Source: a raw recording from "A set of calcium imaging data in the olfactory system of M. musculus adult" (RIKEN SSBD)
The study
In vivo two-photon GCaMP imaging of sensory neuron cell bodies, their axon terminals in olfactory bulb glomeruli, and mitral/tufted (M/T) cells. The collection was made to compare activity during nasal airflow (natural breathing, artificial sniffing or continuous flow) and during odors at several dilutions.

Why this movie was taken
It is one odor trial of a series, in the olfactory bulb of a living, tracheotomized adult mouse. GCaMP3 (brighter when calcium rises) reports M/T cells, inferred to be dendrites in glomeruli. Odor: benzaldehyde 1:100 (inferred from the file label), for 12 s. Artificial sniffing, one cycle per 0.6 s (inferred). Stimulus times were not recorded; onset near 55 s is inferred from sampled trials of the series. Both panels show the same 211 x 32 µm strip, 0.66 µm per pixel, enlarged 3x. Top: fluorescence, fixed contrast, lightly smoothed. Bottom: dF/F against the mean of 48-53 s, 4 µm blur: black no change, red +30%, yellow +80%, white +150% or more, blue -25%, cyan -50%. Frames are 0.103 s apart, each the mean of 3 scans, covering 48.0-75.9 s of an 81 s recording. Detector offset not subtracted; no motion or bleaching correction.

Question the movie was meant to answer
Does M/T fluorescence change around the odor period or with the sniff cycle, and if so when, where in the strip and in which direction?

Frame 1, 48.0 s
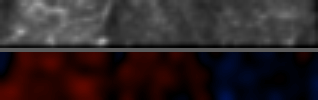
Mitral and tufted cells, the output neurons of the olfactory bulb, are resting between odors but probably still receive rhythmic input from the artificial sniffs. Each sends its apical dendrite into a glomerulus, where axons of sensory neurons that share one odorant receptor release glutamate onto it. Depolarization lets calcium in, and GCaMP3 reports that with a lag of some tenths of a second, so it smooths spiking and may only partly resolve a 0.6 s sniff. In other work, airflow alone can drive this pathway, because some sensory neurons respond to pressure, while periglomerular and short-axon cells inhibit the same tufts. Benzaldehyde could therefore raise or lower calcium, differently in each glomerulus.

The strip probably crosses two or three glomerular territories. The brightest holds looping, dendrite-like processes and compact bright spots, and a narrow dark cleft divides it from dimmer, finer-grained neuropil in the middle and at the far end. Resting brightness reflects GCaMP3 expression as well as calcium. Calcium signal now sits slightly above the pre-odor mean in the bright and middle territories and slightly below it in the far one, all well under 30%. This could be differing sniff phase, spontaneous activity, noise or small tissue movement; one frame cannot separate them.

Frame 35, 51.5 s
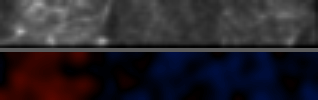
Mitral and tufted dendrites in the brightest territory follow the sniff cycle before any odor arrives: their calcium rises and falls together once every 0.6 s. Peaks reach about +5 to +9% and troughs about -5 to -9% in nearly every cycle, while the cycle average stays at the pre-odor mean. The whole territory brightens and dims in phase, its processes hold their places, and the swing stops at the dark cleft, so tissue movement is an unlikely cause. Airflow is probably the drive. In other work, airflow or artificial sniffing activated receptor axons in about half of all glomeruli, to different degrees (PMC13116878). This territory's receptor may be one of the mechanosensitive ones, though traces of ambient odor in the air could also arrive with each sniff.

The middle and far territories show no clear rhythm. They wander by a few percent, apart from a brief rise to about +7% in the far one near 50.5 s. Airflow therefore drives them weakly or not at all, or their dimmer signal hides a small response. The middle's early rise and the far territory's early dip were both transient.

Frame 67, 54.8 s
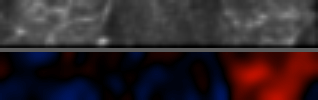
Mitral and tufted dendrites in the far territory now raise their calcium together, while their neighbours do not join. The signal there hovers near its pre-odor mean until about 53 s, rises to about +7% at 53.6 s, falls back by 54.3 s, then climbs to about +14% at 54.8 s, locally near +25%. An arc of beaded processes brightens in place, and the rise stops sharply at the border with the middle territory. This fits a single glomerulus whose dendrites share receptor input, and argues against a whole-field shift.

The 53.6 s rise is no larger than the one near 50.5 s, so it is probably spontaneous or airflow-driven. The latest is steeper and could be the first odor response, but the inferred onset is only near 55 s and GCaMP3 lags, so this is unproven.

The brightest territory keeps its sniff rhythm. After a weak cycle at 52.1 s, its peaks grow to about +10% at 52.8 s and +16% at 54.0 s, then reach +7% at 54.6 s. Its low signal at 54.8 s is the expected trough between sniffs, so the airflow-driven input is still intact.

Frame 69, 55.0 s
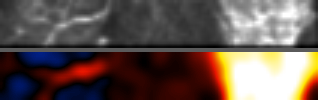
Mitral and tufted dendrites in the far glomerulus now fire strongly together, probably as the first inhalation of benzaldehyde reaches them. Their calcium climbs from about +14% to nearly +100% within 0.1 s, then beyond +150% in much of the territory by 55.0 s. The same beaded arc and branches brighten in place, joined by the neuropil between them, so a focus change cannot explain most of the rise. Such near-synchrony fits shared glutamate input from one receptor type; in other work, gap junctions and external tufted cells amplify it. The timing makes the 54.8 s rise probably its leading edge.

The middle territory stays near baseline, its faint gain perhaps scattered or blurred signal, so the drive is glomerulus-specific. In the first territory, one long dendrite-like process rises to about +30% at the same moment, while the surrounding neuropil dips by about 5%. That could be a single cell excited by the odor among dendrites that are not. The same process and dip appear at odor onset in three repeat trials, so chance tissue movement is an unlikely cause; inhibition is unproven.

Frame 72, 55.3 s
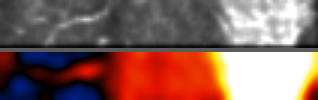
Mitral and tufted dendrites of the middle territory now join the response, about 0.4 s after the far glomerulus. Their calcium stays within about 10% of baseline through 55.1 s, reaches about +16% at 55.2 s, then jumps to roughly +33% by 55.3 s. The rise is nearly even across the territory and stops at the cleft beside the first one. Light scattered from the far glomerulus should instead have grown with it and faded with distance, so this is probably real local activity, and the middle was delayed rather than unresponsive. Its receptor may bind benzaldehyde more weakly, reaching threshold late in the same sniff or on the next; lateral excitation or out-of-focus dendrites are also possible.

The far glomerulus now exceeds +150% almost throughout, and its fluorescence points to about +200%. In the first territory, the long process stays near +20-30%, but its surround misses the airflow-driven peak due at about 55.2 s and stays near -5%. Losing a beat as odor arrives points to suppression of the airflow-driven input. In other work, most such suppression in mitral/tufted dendrites came with reduced glutamate input rather than lateral inhibition (PMC8059884).

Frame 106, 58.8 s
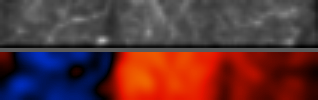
Mitral and tufted dendrites in the middle territory lock to the sniff cycle under odor, while those in the far glomerulus cannot sustain their initial burst. Middle calcium peaks once per 0.6 s sniff: about +44% at 55.4 s, +82% at 56.0 s and +77% at 56.5 s, then declining to about +51% at 58.4 s, with a trough near +32% at 58.7 s. Each inhalation probably delivers a fresh pulse of benzaldehyde to a glomerulus that showed no clear rhythm in air alone, so odor is still being drawn in.

Far calcium exceeds +150% until about 56.3 s, then halves about every 0.5 s until 57.9 s and reaches about +16% by 58.8 s. GCaMP3 alone decays faster in cortical dendrites, halving in about 0.2 s (PMC3465963), so waning firing probably shapes the fall. Receptor neurons desensitizing under strong drive could cause it, perhaps with presynaptic inhibition.

In the first territory, the long process returns to baseline by about 57 s. Its surround settles near -13% and its sniff swing nearly vanishes. Losing both level and rhythm fits suppressed airflow-driven input better than bleaching; a small focus shift could contribute.

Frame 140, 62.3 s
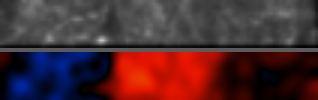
Mitral and tufted dendrites in the middle territory keep answering each sniff while those in the far glomerulus finish adapting. Middle calcium swings between peaks of about +46-55% and troughs of about +29-34% every 0.6 s, around an average that sags only from about +43% to +37%. Such steady pulses show that this glomerulus still receives sniff-timed input, so benzaldehyde is probably still arriving. The far decline, from about +16% to about +5% by 62 s, is then local adaptation rather than odor removal. The strongest early responder ends up the weaker one, and the odor's pattern across glomeruli has changed.

The first territory stays about 8-11% below its mean, and its sniff swing is only about 3% either way, less than half its size before odor. Its remaining peaks fall about 0.17 s before the middle's, so the two glomeruli are not simply sharing scattered light. The dip eases slightly, where steady bleaching should have deepened it. Suppressed airflow-driven input would fit. The tissue also drifts slowly by a fraction of a micrometre, so a focus change could still account for some of the lost brightness.

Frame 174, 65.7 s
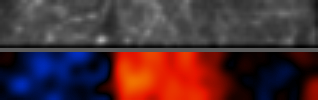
Mitral and tufted dendrites in the middle territory keep pulsing with each sniff, so late in the inferred odor period their response has neither run down nor clearly grown. Calcium still swings by about 10-20 percentage points every 0.6 s. The cycle average dips to about +34% at 62.7 s, rises to about +44% near 64.5 s and returns to about +38% by 65.7 s. This slow waxing and waning could reflect small changes in inhaled odor, in inhibition or in focus. Steady sniff-timed calcium means that benzaldehyde still reaches the receptor neurons and that adaptation here has reached a balance with the drive.

The far glomerulus settles within a few percent of its pre-odor mean and shows no clear rhythm while its neighbour follows every inhalation. The same odor stream therefore still drives one glomerulus and no longer drives the other, which supports local adaptation.

The first territory keeps a shallow dip, averaging about -10% at 63 s and -7% at 65.7 s, with its sniff swing still small. It eases whether the middle waxes or wanes, so the middle's drive does not obviously set the suppression.

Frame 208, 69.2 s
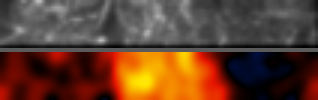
Mitral and tufted dendrites of the middle and first territories switch state near the inferred end of odor, about 67 s, while the far glomerulus stays near its mean. Middle calcium climbs from a trough of about +34% at 66.5 s to about +69% at 67.5 s, and its sniff rhythm fades into a near-flat level of about +56-67%. It had followed the rhythm even at +80%, so indicator saturation does not explain the loss.

The first territory does the opposite. Its dip ends at about 67.2 s and its sniff swing returns, with rising peaks of about +9%, +18% and +26% by 68.4 s. Sniffing therefore continues, and airflow drives this glomerulus again. In three repeat trials the middle also rises 12.0-12.1 s after the far glomerulus first responds, matching the 12 s odor pulse, so this is probably an off-response. The first territory's recovery fits release from odor-linked suppression. The middle's unmodulated rise suggests tonic drive, such as release from inhibition or receptor neurons firing after the odor clears, rather than inhaled pulses of odor. Bleaching cannot explain either change.

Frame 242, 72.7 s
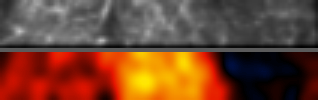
Mitral and tufted dendrites in the middle territory hold a plateau without sniff rhythm, while those in the first territory follow each sniff from a raised level. The middle averages about +60-64%, with patches near +80%, about 6 s past the inferred odor end. GCaMP3 decay alone should be much faster, so firing probably continues. Odor lingering in the air stream should arrive in pulses, as it did before 66.5 s, so a tonic source is more likely: odorant held in the mucus, prolonged receptor firing, or persistent circuit excitation. A brief rebound burst is unlikely.

The first territory's cycle average rises from about +15% to about +25% after 70 s. Its calcium peaks at about +30-37% in each sniff and falls back to about +11-19% between sniffs. The dips are the sniff cycle itself. The swing is now at least as large as before odor, so airflow-driven input is restored on top of a raised baseline, consistent with rebound after suppression.

The far glomerulus stays at its pre-odor mean, so the brightening is not field-wide; lasting adaptation, or mild inhibition, would fit.

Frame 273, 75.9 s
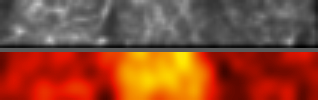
Mitral and tufted dendrites in the far glomerulus become active again about 8 s after the inferred odor end, while those in the first territory keep their raised, sniff-locked activity. Far calcium stays at its pre-odor mean until about 74.4 s, then rises unevenly to about +10% at 75.3 s and about +20% at 75.9 s, more or less evenly across the territory. A smaller rise at this stage occurs in three repeat trials, so a chance focus shift is unlikely. Adapted receptor input or inhibition has probably recovered enough for airflow-driven or spontaneous activity to return, and the long silence was reversible.

The first territory still peaks once per sniff, at about +43% at 74.4 s, +40% at 75.0 s and +37% at 75.6 s, with troughs rising from about +14% to +20% or more. Its cycle average stays near +30%, so its lower level in the last view is a phase of the sniff cycle rather than a fading rebound. Nothing here shows mutual inhibition with the far glomerulus.

The middle holds near +60-70% with no clear sniff rhythm, so its late tonic response outlasts this movie.

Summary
Each glomerulus pools input from sensory neurons sharing one receptor and passes it to mitral/tufted dendrites, while local interneurons shape the output. Before odor, dendrites in the first territory rise and fall with every 0.6 s sniff, by about 7% either way, probably driven by airflow; the middle and far territories show no clear rhythm. From 54.8 s the far dendrites brighten together, passing +150% by 55.0 s. The middle follows about 0.4 s later, reaches about +80% by 56.0 s, and then pulses with each sniff around +40%. The far response falls to about +16% by 58.8 s and near baseline by 62 s, probably through receptor desensitization and inhibition. The first territory dips by about 10% and loses most of its rhythm. Near 67 s this reverses: the first territory regains its rhythm around +15 to +30%, while the middle climbs to about +60-70% and loses its rhythm. The far glomerulus reactivates weakly after 74.4 s. The odor thus changes both which glomeruli are active and which follow the sniff.

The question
Answered for this strip. Fluorescence changes around the inferred odor period in each territory: far up strongly but transiently (54.8-58.8 s), middle up from 55.2 s to the end, first down (about 55-67 s) and then up. It also changes with the sniff cycle. The first territory is sniff-locked before and after odor and only weakly during it; the middle is clearly locked only during odor, peaking about 0.17 s after the first; the far glomerulus shows no clear locking. The same pattern appears in three repeat trials, where the middle's late rise again comes 12.0-12.1 s after the first response, matching the 12 s pulse. Valve times are still unrecorded, so absolute latency is uncertain, and the uncorrected detector offset makes percentages approximate.

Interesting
1. The middle territory strengthens at the inferred odor end and outlasts it by about 9 s without sniff rhythm, although the first territory shows that sniffing continues. Inhaled odor pulses are therefore an unlikely source; odorant held in the mucus, prolonged receptor firing or persistent circuit excitation could explain it. The change is very likely real; its cause is not known. Record odor concentration and image receptor axon terminals alongside.

2. The far glomerulus responds first and strongest but falls silent within about 7 s, while its neighbour still follows each sniff. This could reflect receptor adaptation or inhibition, making early activity most informative about odor identity. The decline is very likely real; the mechanism is a guess. Compare dilutions and axon-terminal calcium, and block GABA receptors locally.

3. The odor suppresses an airflow-driven glomerulus and releases it afterward, with a rebound. Loss of both level and rhythm, repeated across trials, makes suppression likely, though slow drift of a fraction of a micrometre may affect its size. The cause could be lateral inhibition, but other work finds that most such suppression reflects reduced glutamate input (PMC8059884). Image glutamate release, then silence inhibitory interneurons.

